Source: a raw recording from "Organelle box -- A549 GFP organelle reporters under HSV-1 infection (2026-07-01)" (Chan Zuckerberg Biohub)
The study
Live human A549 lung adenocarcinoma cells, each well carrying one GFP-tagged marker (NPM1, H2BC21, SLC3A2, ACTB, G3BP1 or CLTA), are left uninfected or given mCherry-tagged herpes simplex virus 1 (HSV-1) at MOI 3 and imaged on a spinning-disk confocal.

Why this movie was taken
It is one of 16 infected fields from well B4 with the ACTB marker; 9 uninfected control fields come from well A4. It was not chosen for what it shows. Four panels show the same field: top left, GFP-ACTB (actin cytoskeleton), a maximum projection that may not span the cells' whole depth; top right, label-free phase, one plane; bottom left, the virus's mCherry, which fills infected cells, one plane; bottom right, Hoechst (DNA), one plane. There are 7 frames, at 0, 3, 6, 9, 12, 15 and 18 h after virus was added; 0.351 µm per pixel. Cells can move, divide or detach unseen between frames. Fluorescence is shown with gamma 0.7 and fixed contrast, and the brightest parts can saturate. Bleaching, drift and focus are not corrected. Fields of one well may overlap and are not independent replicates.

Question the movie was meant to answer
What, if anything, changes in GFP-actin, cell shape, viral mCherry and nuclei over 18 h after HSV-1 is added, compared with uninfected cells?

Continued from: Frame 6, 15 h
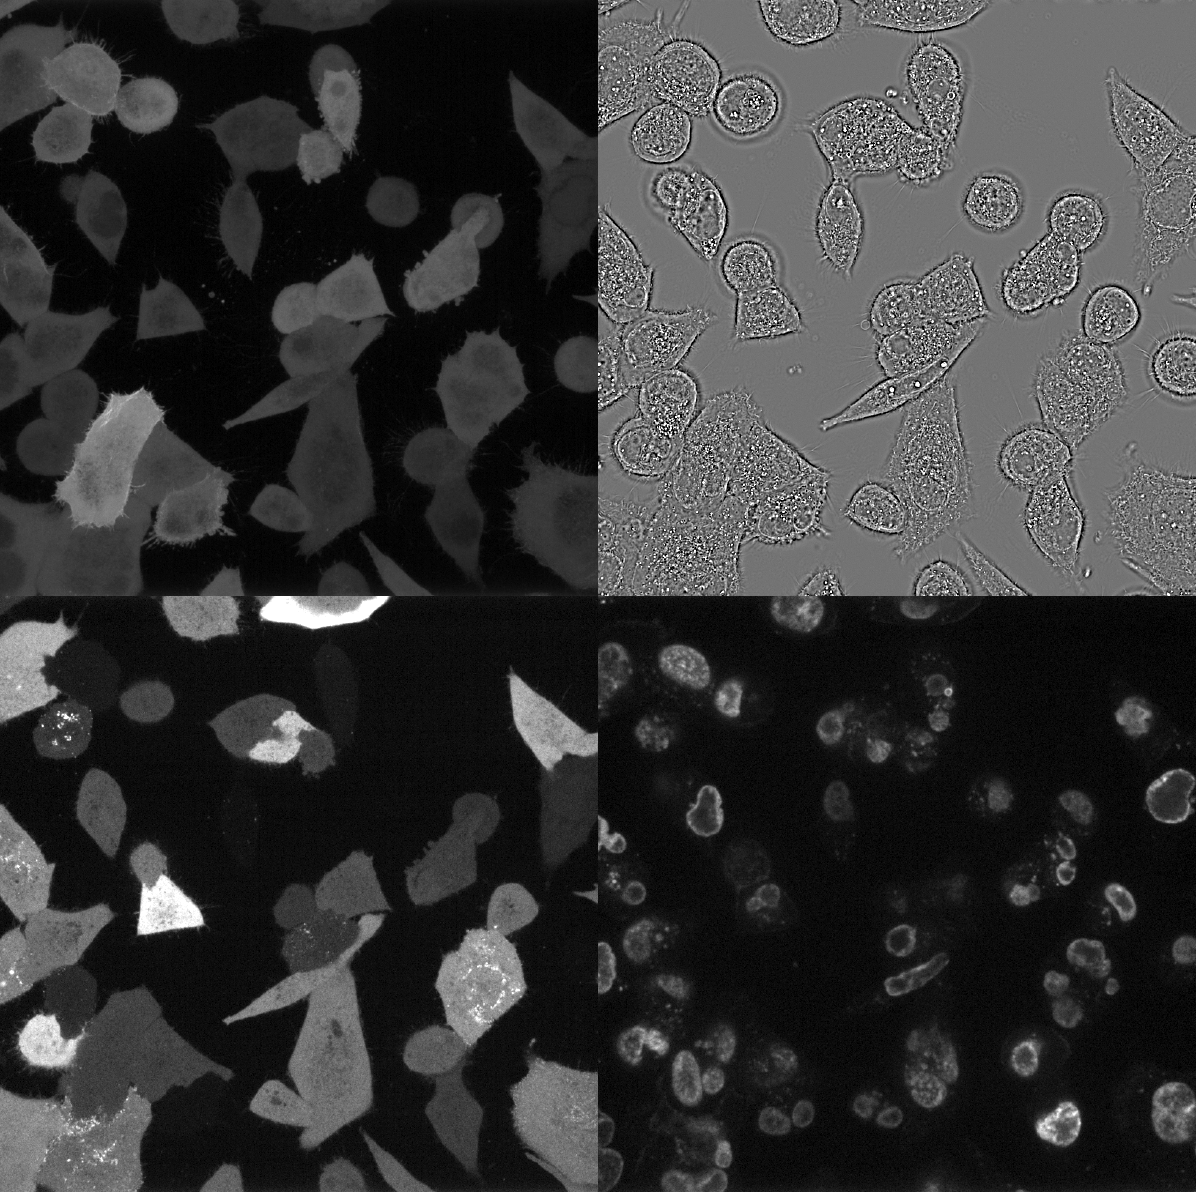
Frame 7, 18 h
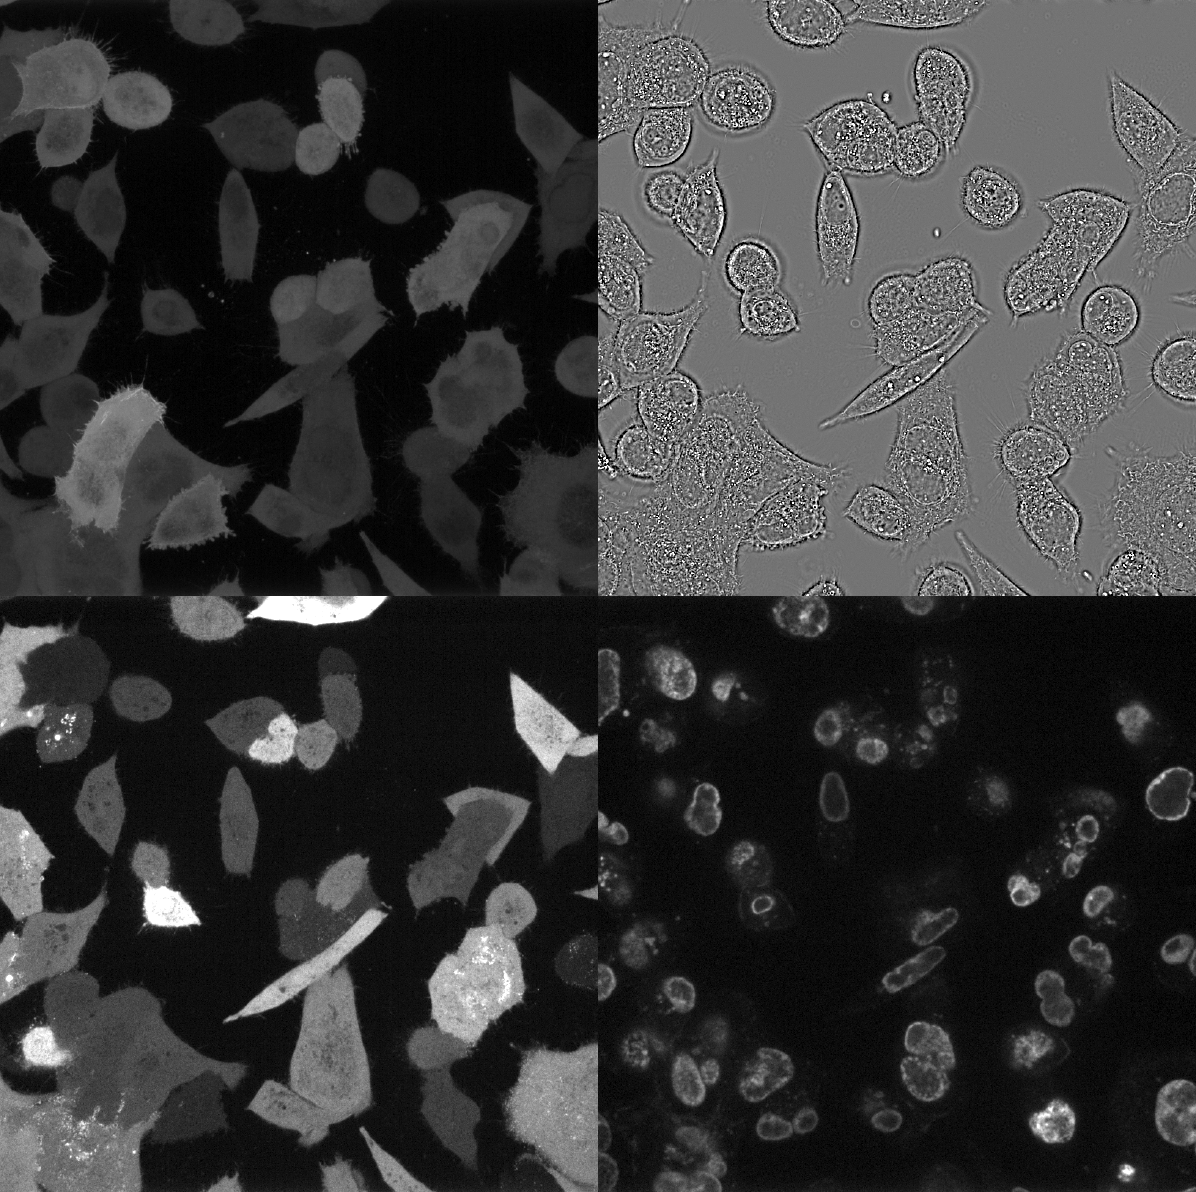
Late responders are joining while heavily infected cells stay attached, so by 18 h this is prolonged viral expression rather than mass lysis. The slender spindle cell above mid-field has gone from almost no mCherry to a clear signal, and its nucleus now has a smooth Hoechst rim, probably chromatin pushed outward as viral DNA replicates. The ruffled cell beside the strongly labelled one is faintly positive, whereas the round cell above mid-field remains negative.

Reporter level still does not dictate shape. The brightest polygonal cell has drawn in around a small, ring-like nucleus, yet a formerly round positive cell on the right has spread in a broad apron around the merged pair. The mCherry boundary between them stays sharp, arguing against fusion there. GFP-ACTB persists in cortex and spikes, so adhesion and contractility are being rebalanced, not abolished. Its level has nonetheless fallen by about 38% since 0 h, against 6-20% in uninfected fields, so bleaching explains only part of the loss.

Puncta that encircled the centre of the multinucleate cell have regrouped into clumps and an arc beside the nuclei, consistent with continued transport. Dark, mCherry-excluding spots in several cells are probably vacuoles. Uninfected fields are now 90-100% covered with textured nuclei, against 48% here, so sustained retraction and rimmed nuclei belong to the virus-treated well.

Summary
A549 shape reflects a balance: cortical actomyosin pulls inward while actin-linked adhesions and protrusions hold the cell spread. At 0 h this balance maintains a flat sheet covering about 82% of the field. By 3 h edges have begun to retract, and by 6 h cover is 52% and many cells are spheres or spindles beside retraction fibres, while mCherry is only just appearing. Adhesion or tension therefore changed before detectable viral expression, which points to entry or early viral functions. In infected fibroblasts, vhs lowers integrin and focal-adhesion transcripts (PMC7925104).

By 9 h mCherry is clear but very unequal, and many nuclei have Hoechst pushed into rims or clumps, as when HSV-1 replication compartments displace chromatin outward (PMC6832731). From 12 to 18 h reporter rises and late cells join, including the slender spindle cell above mid-field, but the population does not lyse en masse. Some round cells flatten again while others draw in, leaving cover at 46-48%. GFP-ACTB remains in cortex, spikes and ruffles, so cells keep a working actin system as nuclei are reorganised.

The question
Compared with uninfected cells, spreading, nuclei and reporter all differ clearly. Viral mCherry is absent at 0 h and faint at 6 h; cells clearly positive make up about 44% of cell area at 9 h and 95% at 18 h. Three uninfected fields never gain it. Cells lose the spread sheet by 6 h and do not recover it as a population, whereas uninfected fields fill from 66-70% to 90-100% cover, with only occasional round cells, some of them dividing. Nuclei change from textured to rimmed or hollow from 9 h; uninfected nuclei stay mostly textured, although rounded cells leave the Hoechst plane. GFP-actin is redistributed with shape and not visibly dismantled. It dims by about 38% over 18 h, against 6-20% in uninfected fields, so bleaching is not the whole cause; reduced host synthesis, or round cells extending beyond the projection, could add to it. Two other infected fields agree on cover, mCherry and dimming. The retraction therefore goes with virus treatment even though it precedes reporter. These are still one infected and one uninfected well, with no mock inoculum described, so the movie cannot separate viral proteins from other components of the inoculum.

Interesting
1. *Rounding is reversible in single cells, not in the population.* A positive cell on the right, round at 15 h, spreads around its neighbour by 18 h, yet total cover hardly changes after 9 h. Infected cells may rebuild adhesions after an early contractile response. I am confident of the respreading, less so of its cause. Test: mock and UV-inactivated virus, faster imaging, paxillin and myosin markers, ROCK inhibition.

2. *Nuclear remodelling and reporter are loosely coupled.* At 9 h some reporter-poor cells already have hollow nuclei. Reporter may lag replication, or cells may receive different genome numbers; some lobed nuclei predate infection. Moderate confidence. Test: track cells, then stain ICP4 and ICP8, count viral genomes by FISH, and block viral DNA synthesis with acyclovir.

3. *Paired cells become single multinucleate cells.* Two pairs with matching markers merge by 12 h and stay joined to 18 h, while most touching cells keep sharp mCherry borders. Failed division fits the matching, sister-like pairs; virus-driven fusion is the alternative. In one of these cells mCherry puncta ring a Hoechst-poor centre between the nuclei at 15 h, then clump, perhaps as lysosomes, aggregates or assembly sites around a shared centrosomal region. The merged outlines and the rearrangement are clear; cause and identity are guesses. Test: imaging every few minutes with a membrane marker, and LAMP1, Golgi, centrosome and capsid staining with nocodazole.

